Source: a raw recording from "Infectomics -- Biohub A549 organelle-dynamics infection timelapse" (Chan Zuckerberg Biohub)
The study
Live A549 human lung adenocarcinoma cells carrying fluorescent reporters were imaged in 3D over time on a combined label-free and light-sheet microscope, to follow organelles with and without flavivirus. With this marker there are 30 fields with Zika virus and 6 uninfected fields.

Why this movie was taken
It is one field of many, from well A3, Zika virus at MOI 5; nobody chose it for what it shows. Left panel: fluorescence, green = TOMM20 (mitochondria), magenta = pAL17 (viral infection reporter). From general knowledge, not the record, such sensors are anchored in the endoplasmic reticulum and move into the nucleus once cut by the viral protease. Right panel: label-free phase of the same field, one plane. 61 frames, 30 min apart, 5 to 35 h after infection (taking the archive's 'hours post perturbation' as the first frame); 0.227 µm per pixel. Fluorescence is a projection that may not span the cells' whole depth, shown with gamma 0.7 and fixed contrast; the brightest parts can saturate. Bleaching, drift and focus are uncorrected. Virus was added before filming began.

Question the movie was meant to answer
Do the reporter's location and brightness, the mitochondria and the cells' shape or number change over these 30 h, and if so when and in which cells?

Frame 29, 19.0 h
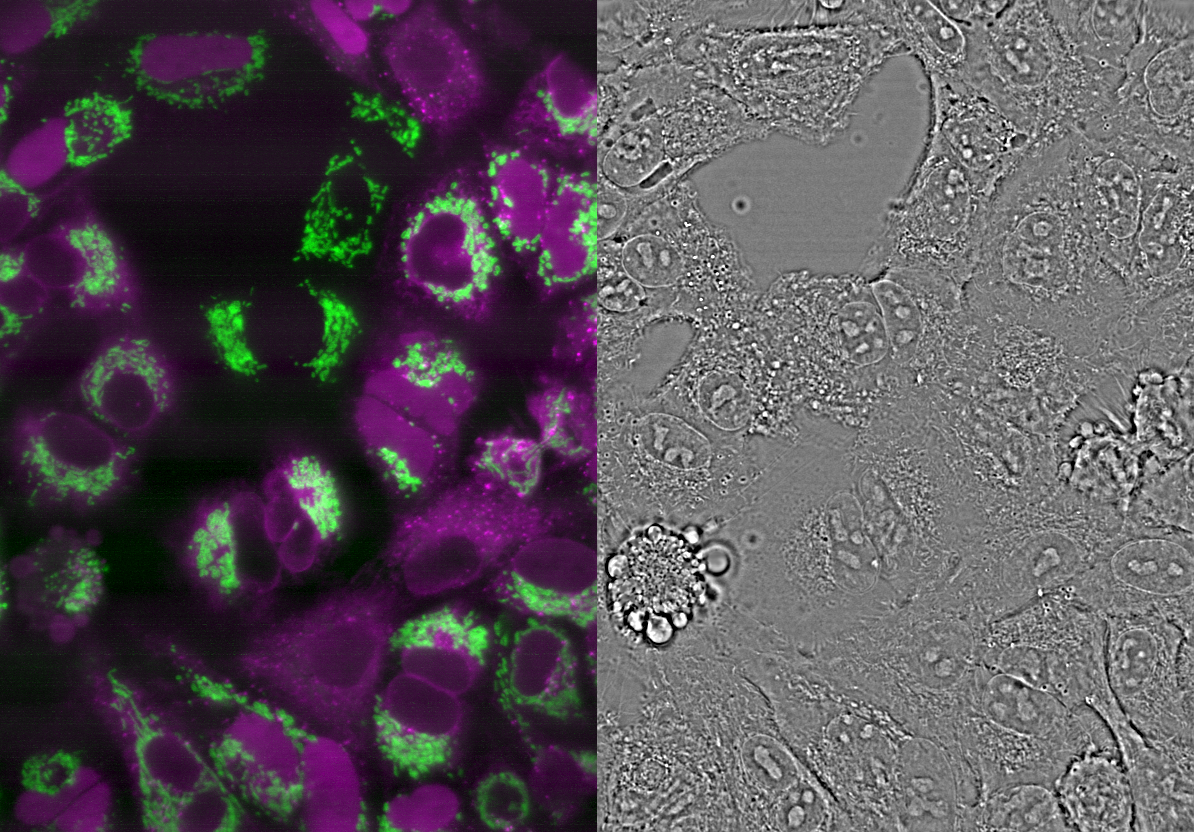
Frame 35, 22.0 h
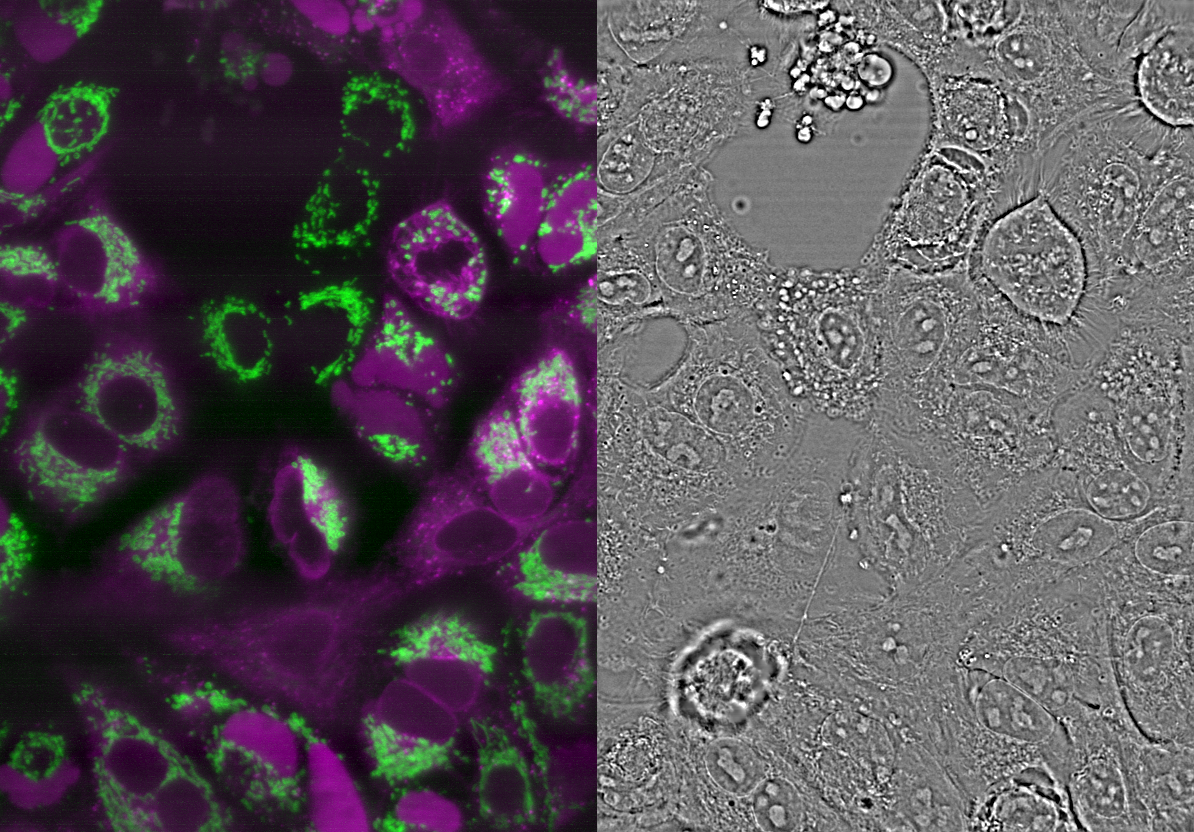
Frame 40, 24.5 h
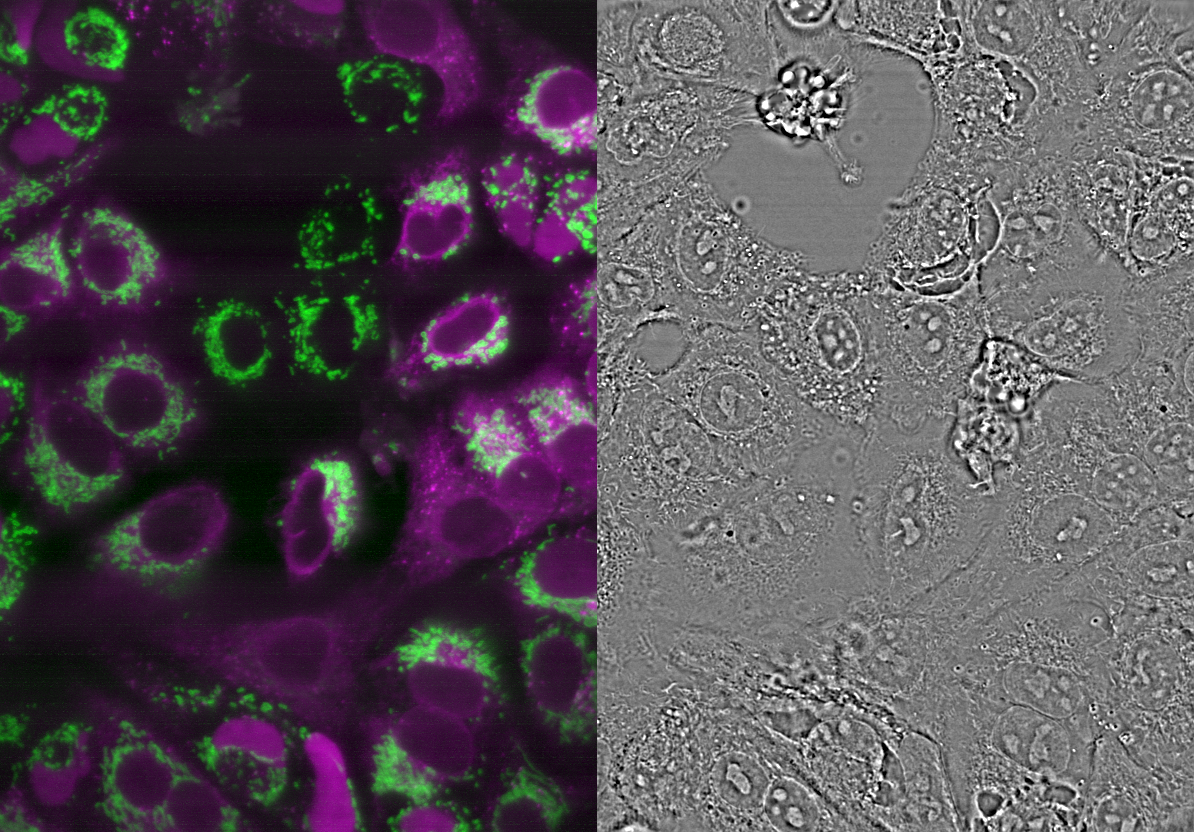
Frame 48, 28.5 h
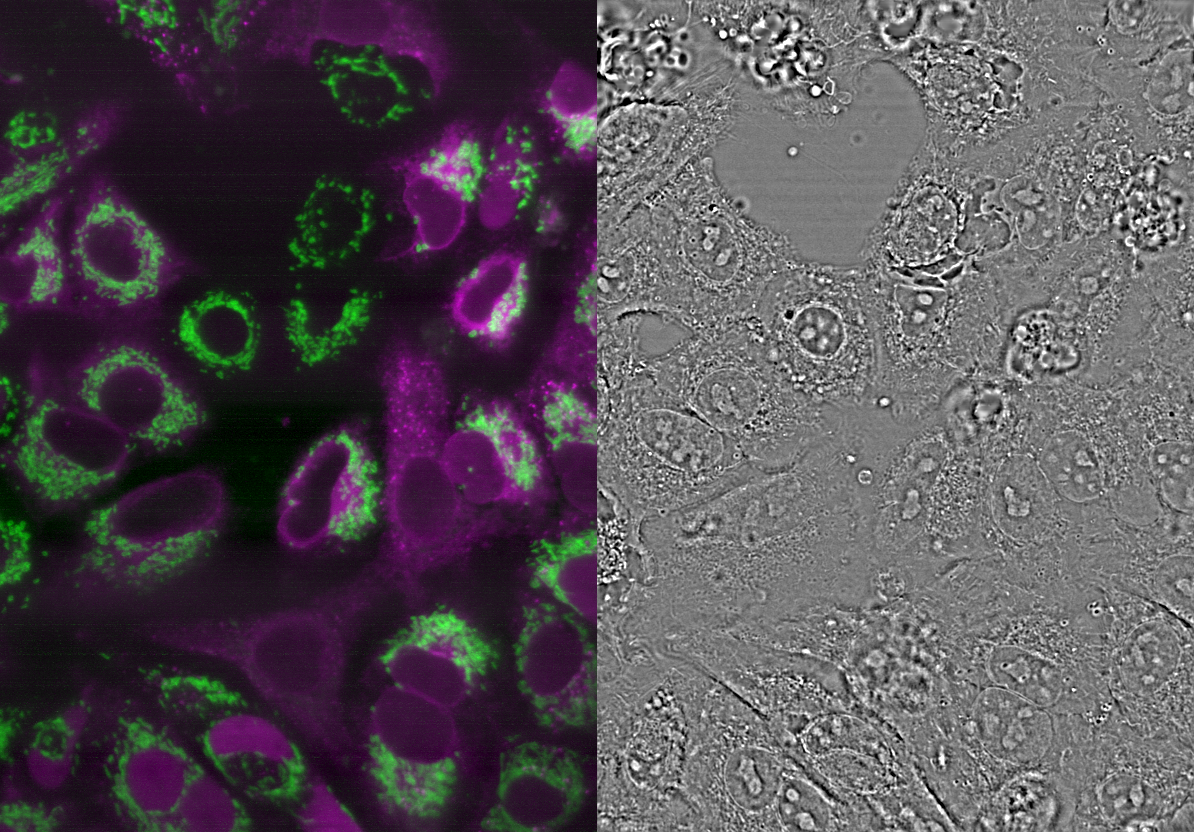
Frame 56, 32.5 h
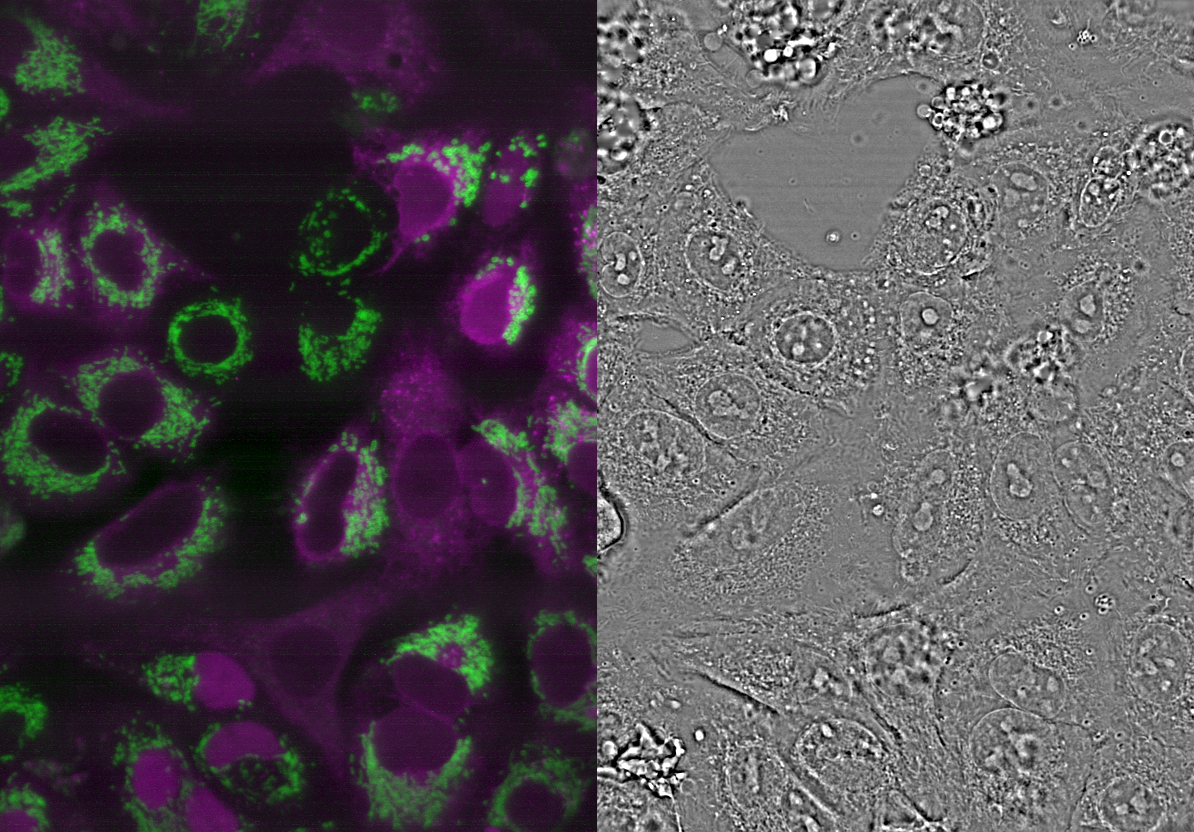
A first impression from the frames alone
Remains of an infected casualty may settle on, or be taken up by, an unswitched neighbour rather than float away. Seen in phase: the dead two-nucleus cell becomes a smooth ball at about 20-22 h and breaks into a loose mottled mass at 23 h. A blurred cluster of droplet-like bodies then appears over the edge of the triangular cell by about 24.5-25.5 h and stays there to about 33 h, though free debris should drift. I noted earlier that the casualty had detached, and this weakens that reading. Established: epithelial cells can bind and engulf apoptotic bodies. Inference: the triangular cell tethers or engulfs the remains. If so, it does so for about 9 h without its reporter filling the nucleus, which bears on whether corpses pass on infection. Continuity between ball and patch is not proven at this sampling.

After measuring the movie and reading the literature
Dead-cell debris rests on a living neighbour
In one Zika-treated field, blurred droplets, probably the remains of a nearby dead cell, lay over one living neighbour's nucleus for about nine hours before that cell rounded up and apparently divided; dead cells that stay put are common in these cultures, and whether the neighbour swallowed anything cannot be tested here.

What cannot be tested comes first: without the 3D stack or a membrane or corpse label, this movie cannot separate debris lying on a cell from debris inside it. It concerns one corpse and one recipient.

A cell with two nuclei blebs at 18.5 h, rounds into a ball about 23 µm wide by 20-21.5 h, and is a mottled mass at 23 h. At 23.5-24 h it is not detected. From 24.5 h blurred droplets appear on the adjoining triangular, TOMM20-poor cell, moving in from the ball's side until about 26.5 h, then staying until about 34 h. Phase texture there rises from 0.8-1.0 to 1.5-1.9 times the field median. The first reader was largely right, except that the patch lies mostly over the nucleus. Fluorescence fades too early to bridge the gap, so origin is inferred.

The droplets are out of focus beside sharp neighbours, and hide the nucleoli, while the reporter over the nucleus stays smooth (0.022-0.035, against about 0.2 over a vacuole). That favours debris on top. Against it, reporter voids in the cytoplasm under the patch exceed those elsewhere at frames 40, 42, 51 and 54, though not at 46-50. Settling is about 70% likely and uptake about 12%.

The reporter's nucleus/ring ratio stays at 0.64-0.71, in 1 of 1 cell. The cell retracts at 34.5 h and is two rounded bodies at 35 h, apparently a division. Whether it was infected is unknown, so the movie does not bear on whether corpses transmit infection.

Could the processing create this? The phase is a single plane, so debris above it would blur and could vanish between frames, which may explain the gap. The fluorescence projection merges depths and may miss the cell's top, so it could hide a vacuole. Neither would make a patch last about 9 h in one place while neighbours stay sharp; stage shifts are mostly 2-5 px.

Lingering remains are common. I followed one further corpse here, and at least one each in B3, A4 and B2, for roughly 10 h or more; one small debris-like body stayed around a cell in uninfected A2_0002, though it shifts position and its depth is unknown. A2_0007 showed only a cell's own droplets in the crop checked. These were picked because debris was visible, so they give no rate, and a ragged object at frame 29 at the right of this field is gone by frame 32. They suffice to show that staying put needs no special explanation.

No paper accompanies the record. The nearest paper opened, PMC6695441, shows non-professional engulfment of dead cells; nothing beyond one more instance is left as new.

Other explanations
1. Engulfment by the triangular cell (about 12%). For: long stay over the nucleus; void excess in some frames; epithelial cells can do it. Against: smooth reporter over the nucleus, no void excess at 46-50, no distinct cluster in the bodies at frame 61.
2. The cell's own vacuoles or droplets (about 10%). For: the patch builds over 1-1.5 h, and an uninfected cell in A2_0007 carries its own perinuclear droplets for many hours. Against: those are small, sharp and in focus; here droplets are blurred and arrive from outside the nucleus.
3. Debris from another corpse or the lower neighbours (about 25% for origin; compatible with settling). For: the two-frame gap and droplets strung along the lower cell's edge. Against: the ball itself drifted towards the site (x 96 at frame 31, about 140 at 37).
4. Focus, projection or reconstruction artefact (under 5% for the patch existing). See full report.
5. Corpse passing on infection: no support. No reporter step in 1 of 1 cell; it may already have been infected or refractory, and virus was added to the whole well.

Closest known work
Nearest opened: PMC6695441 (passages read): 21 normal tissue cell lines, including BEAS-2B lung epithelium (11.5%), engulf heat-killed cells of their own kind, scored with two dyes. Same: ordinary cells handling dead neighbours. Differs: no virus, and internalisation was measured; here it is not shown.
PMC5850402 (passages read): live A549 cells with a cleavable Zika reporter; infected cells switch to nuclear signal and die. Same cell type and comparable reporter. Differs: the passages read do not follow corpses.
PMC7448217 (passages read): airway epithelial cells engulf apoptotic cells; no virus.
PMC5743670 (passages read): review of efferocytosis of pathogen-infected cells; nothing on Zika debris on epithelium in the passages read.
PMC12282190 (abstract opening only): African swine fever virus, apoptotic-body-mediated transmission in macrophages.
PMC5158079 (abstract opening only): epithelial neighbours efferocytose extruded apoptotic cells with bound bacteria.
Left as new: only a single described instance; no new mechanism.

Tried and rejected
Tracing the corpse by its own fluorescence: fades before the patch appears. Texture tracking across 37-40: breaks at 38-39. Automatic linking of debris across movies: picked up ordinary textured cells even in early frames, so not used; repeats are by eye and were chosen because debris was visible, so they do not give a rate. Cytoplasmic void test: mixed. Frame-to-frame pattern correlation: also high before the patch arrived, so only the shifts are used, cautiously. Nuclear segmentation failed or leaked in several frames before 33, so those ratios are not used. Searches for Zika debris uptake by epithelial cells: no direct match.

